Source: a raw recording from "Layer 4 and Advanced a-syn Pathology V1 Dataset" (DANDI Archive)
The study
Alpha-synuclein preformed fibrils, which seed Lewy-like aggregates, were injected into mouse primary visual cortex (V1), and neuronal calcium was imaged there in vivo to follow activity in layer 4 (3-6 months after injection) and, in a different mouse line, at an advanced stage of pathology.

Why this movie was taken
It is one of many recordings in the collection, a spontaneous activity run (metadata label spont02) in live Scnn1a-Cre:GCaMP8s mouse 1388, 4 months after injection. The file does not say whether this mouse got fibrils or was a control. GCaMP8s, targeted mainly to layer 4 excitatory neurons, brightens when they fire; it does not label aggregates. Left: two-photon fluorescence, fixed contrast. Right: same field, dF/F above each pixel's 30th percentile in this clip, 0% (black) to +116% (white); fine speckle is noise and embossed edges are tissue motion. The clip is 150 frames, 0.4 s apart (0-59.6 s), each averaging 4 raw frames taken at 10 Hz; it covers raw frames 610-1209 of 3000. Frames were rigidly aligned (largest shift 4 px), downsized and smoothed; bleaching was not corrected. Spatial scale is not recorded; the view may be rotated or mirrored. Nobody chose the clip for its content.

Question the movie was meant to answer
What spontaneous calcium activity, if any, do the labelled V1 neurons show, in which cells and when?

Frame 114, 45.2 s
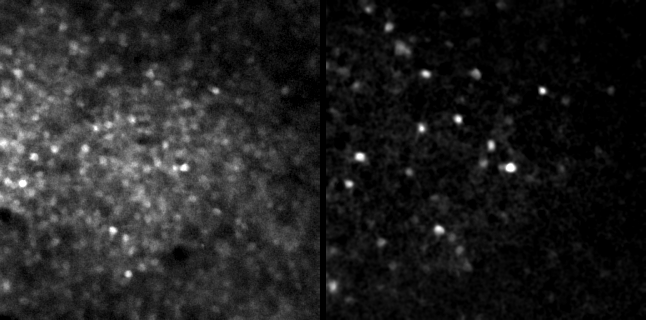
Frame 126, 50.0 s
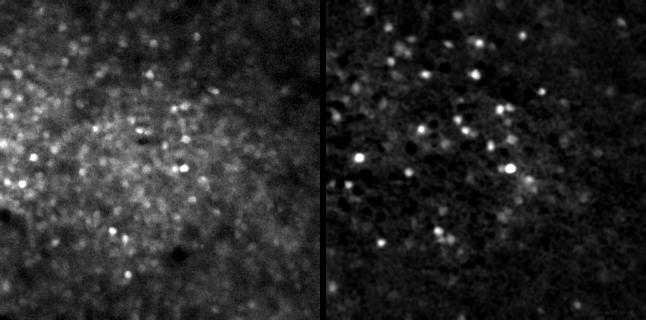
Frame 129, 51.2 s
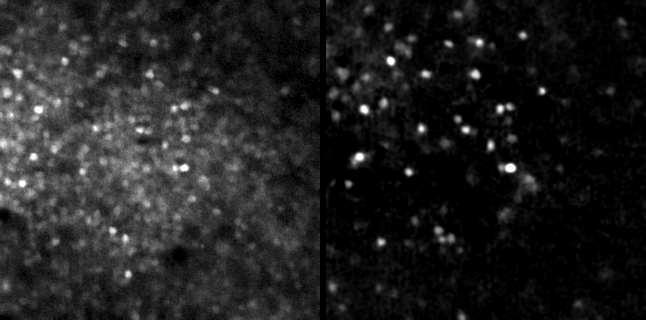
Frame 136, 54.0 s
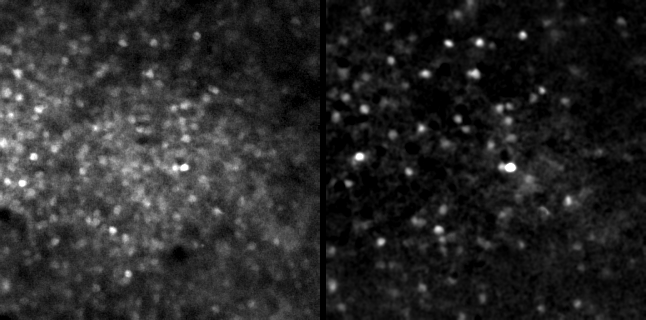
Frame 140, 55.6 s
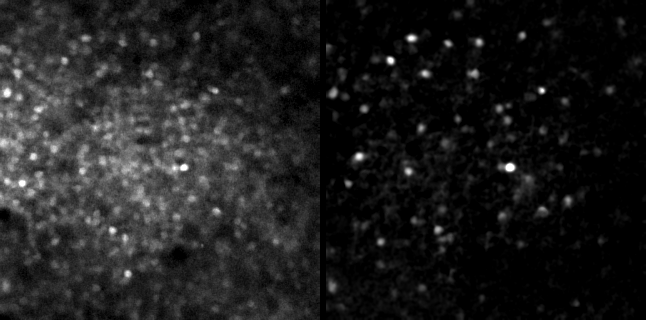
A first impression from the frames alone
One set of labelled neurons is replaced by a nearly non-overlapping set that stays co-active for about ten seconds. Seen: until about 42 s, scattered neurons trade activity within seconds. From 43.2 s a different set switches on one cell after another: about seventeen by 45.2 s and more than thirty by 50.4 s. They stay bright together instead of turning over. My earlier counts found only about seven of roughly 75 previously strong cells in the plateau. Known: GCaMP8s decays much faster than this after a brief burst, and ensembles of co-active neurons are known in spontaneous V1 activity. Inference: one ensemble replaced another because of a change in arousal, gaze or light, or through shared inhibition. The exclusivity and the long hold are unusual for sparse spontaneous layer 4 activity. The main rival is a small, lasting change of imaging depth, listed separately.

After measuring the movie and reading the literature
One group of brain cells gives way to another
In one minute of one mouse's visual cortex, 52 of 342 marked cell spots dimmed after the tissue jolted and 44 others then lit up over several seconds and stayed bright for up to ten or more, which is probably a change in which cells were firing, although a small change of imaging depth has not been excluded.

The test that would decide the cause, comparison with a z-stack or a structural label, cannot be run on these files; nor are running, pupil or eye records present. What follows concerns one event in one mouse of unknown treatment.

For the first 38 s, layer-4-targeted neurons brighten and fade within seconds. From frame 97 a set of 52 of 342 regions dims, reaching the floor by about frame 116. From frame 108, 44 other regions brighten; the strongest 24 switch on over about 7 s and most stay bright until frames 136-143. Control windows and shuffled traces never reached these counts, whatever neuropil correction or threshold was used. The observation stands, with two limits. The overlap of 7 strong cells equals chance (8.9); what disappears is the usual carry-over of 15-22. And only 11 regions individually held for a full 10 s.

The change begins with a jolt: the alignment shift jumps 4 px at frame 99 and relaxes to about 1 px. A changed focal depth is therefore the serious rival. Evidence against it: the new cells are dark at peak displacement; 6 of 24 rise mainly within one 0.4 s frame, at different times; order of switching off is unrelated to order of switching on; rising and falling patterns differ; and 20 of 24 were already faint cell bodies. Evidence for it: the other 18 rise more gradually; later cells tend to lie on one side (p=0.028, uncorrected); structure elsewhere altered and recovered with the plateau; correlation of early-defined somas fell to 0.63, against 0.87-0.91 in four other movies; and 63% of dimmed regions went below their earlier minimum. My structural measure barely noticed a simulated blur. I put a mainly neural origin at about 60% and a mainly axial one at about 30%.

The new set had co-fluctuated weakly beforehand (0.097 against 0.015), which suits a pre-existing group but also a shared wobble. Movement, arousal, gaze and light remain untested as causes.

None of five other movies shows an event as large, though rec_16239269 had 23 rising and 33 falling of 285, above its null, and softer boundaries occur elsewhere. Averaging and baseline subtraction cannot exchange cells; single-plane imaging could create the appearance, and the excerpt hides recurrence.

The record does not mention the event and no source paper was found. Paired activated and silenced sets are known in mouse visual cortex, during stimulation and faster (PMC11015011). What would be new is a slow spontaneous layer-4 example, if depth is excluded.

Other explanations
1) AXIAL SHIFT or slow tissue relaxation as the main cause, about 30%; a small contribution alongside neural change is likely. For: every item under 'against' above. Against: items 1-6. Limits: items 3 and 4 exclude only a single rigid out-and-back path; slow calcium decay could weaken both; a tilted or multi-step path could evade them. Items 5 and 6 bound only large shifts. There was no axial positive control, and a simulated 1 px blur hardly moved my structural measure (0.968 to 0.966).

The next two are causes within the 60% neural explanation, both untested:
2) MOVEMENT OR AROUSAL. For: down cells fell at the motion event. Against: the up set waited about 4 s; smaller jumps at frames 41 and 55 had no plateau.
3) LIGHT, GAZE OR EYELID change. For: held, spatially intermixed sets (nearest changed neighbour has the same label in 50%, permutation mean 50%). Intermixing fits other causes too. Against: no eye or stimulus data.

4) NOISE, bleaching, lateral misregistration or processing, about 10% together. Against: counts exceed null and controls; residual shifts equal before and during the plateau. PROCESSING: 4-frame averaging and smoothing can soften onsets but not exchange cells. The dF/F percentile baseline can exaggerate the display, but I measured the left fluorescence panel. Clipping affects 6 of 24 strong cells. Excerpting (raw frames 610-1209 of 3000) hides whether the sets recur and cuts off some offsets. Single-plane imaging is the one step that could create the appearance, through rival 1.

5) FIBRILS: untestable, group not stated.

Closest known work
Nearest: PMC11015011 (opened, passages). Onsembles and offsembles in mouse visual cortex: one set active while a distinct set is inactivated. Same: paired activation and silencing. Differs: its ensembles were studied during visual stimulation, with effects peaking about 0.4 s after ensemble onset. Left as new, if neural: one spontaneous layer-4 example with recruitment over about 7 s and a hold of many seconds.

PMC8376248 (opened, passages): spontaneous and evoked ensembles in layer 2/3 of mouse visual cortex. Same: co-active groups without a changing stimulus. Differs: layer and timescale; no replacing block seen in the passages read.

PMC5030095 (opened, passages): locomotion modulation in layers 2/3 and 4. Same: layer 4 and state. Differs: measured running, no set replacement in the passages read.

PMC12893793 (opened, passages): luminance coding in V1 layer 2/3. Supports a light cause in principle; stimulus-controlled.

PMC7318612 (opened, passages): axial motion of several microns in awake V1; somata change relatively little with a few microns. Informs rival 1.

PMC8643497 (opened, passages): raised spontaneous activity and synchrony in layer 2/3 somatosensory cortex after fibril seeding. Differs: area, layer; group unknown here.

PMC11289260 (not opened, abstract only): transient to sustained visual responses during locomotion.

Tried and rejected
Lateral misregistration and lateral displacement as driver: not supported. Overlap below chance: rejected, 7 against 8.9. Neuropil coefficient and threshold dependence: none seen. Clip-end truncation as the reason for unrelated onset and offset order: rejected. Spatial segregation of the sets: none. Onset gradient in y (p=0.088) and radius (p=0.99): none shown; in x weakly present.

Measures I do not rely on: the far-from-active mask (partly circular and insensitive to mild blur); stability of the 246 other ROIs (selected as unchanged); the change-peak detector, which missed even this event, and motion jumps for rec_16239269. Field matching within the mouse failed. One script failed and was rerun. The last literature search was refused over the limit.

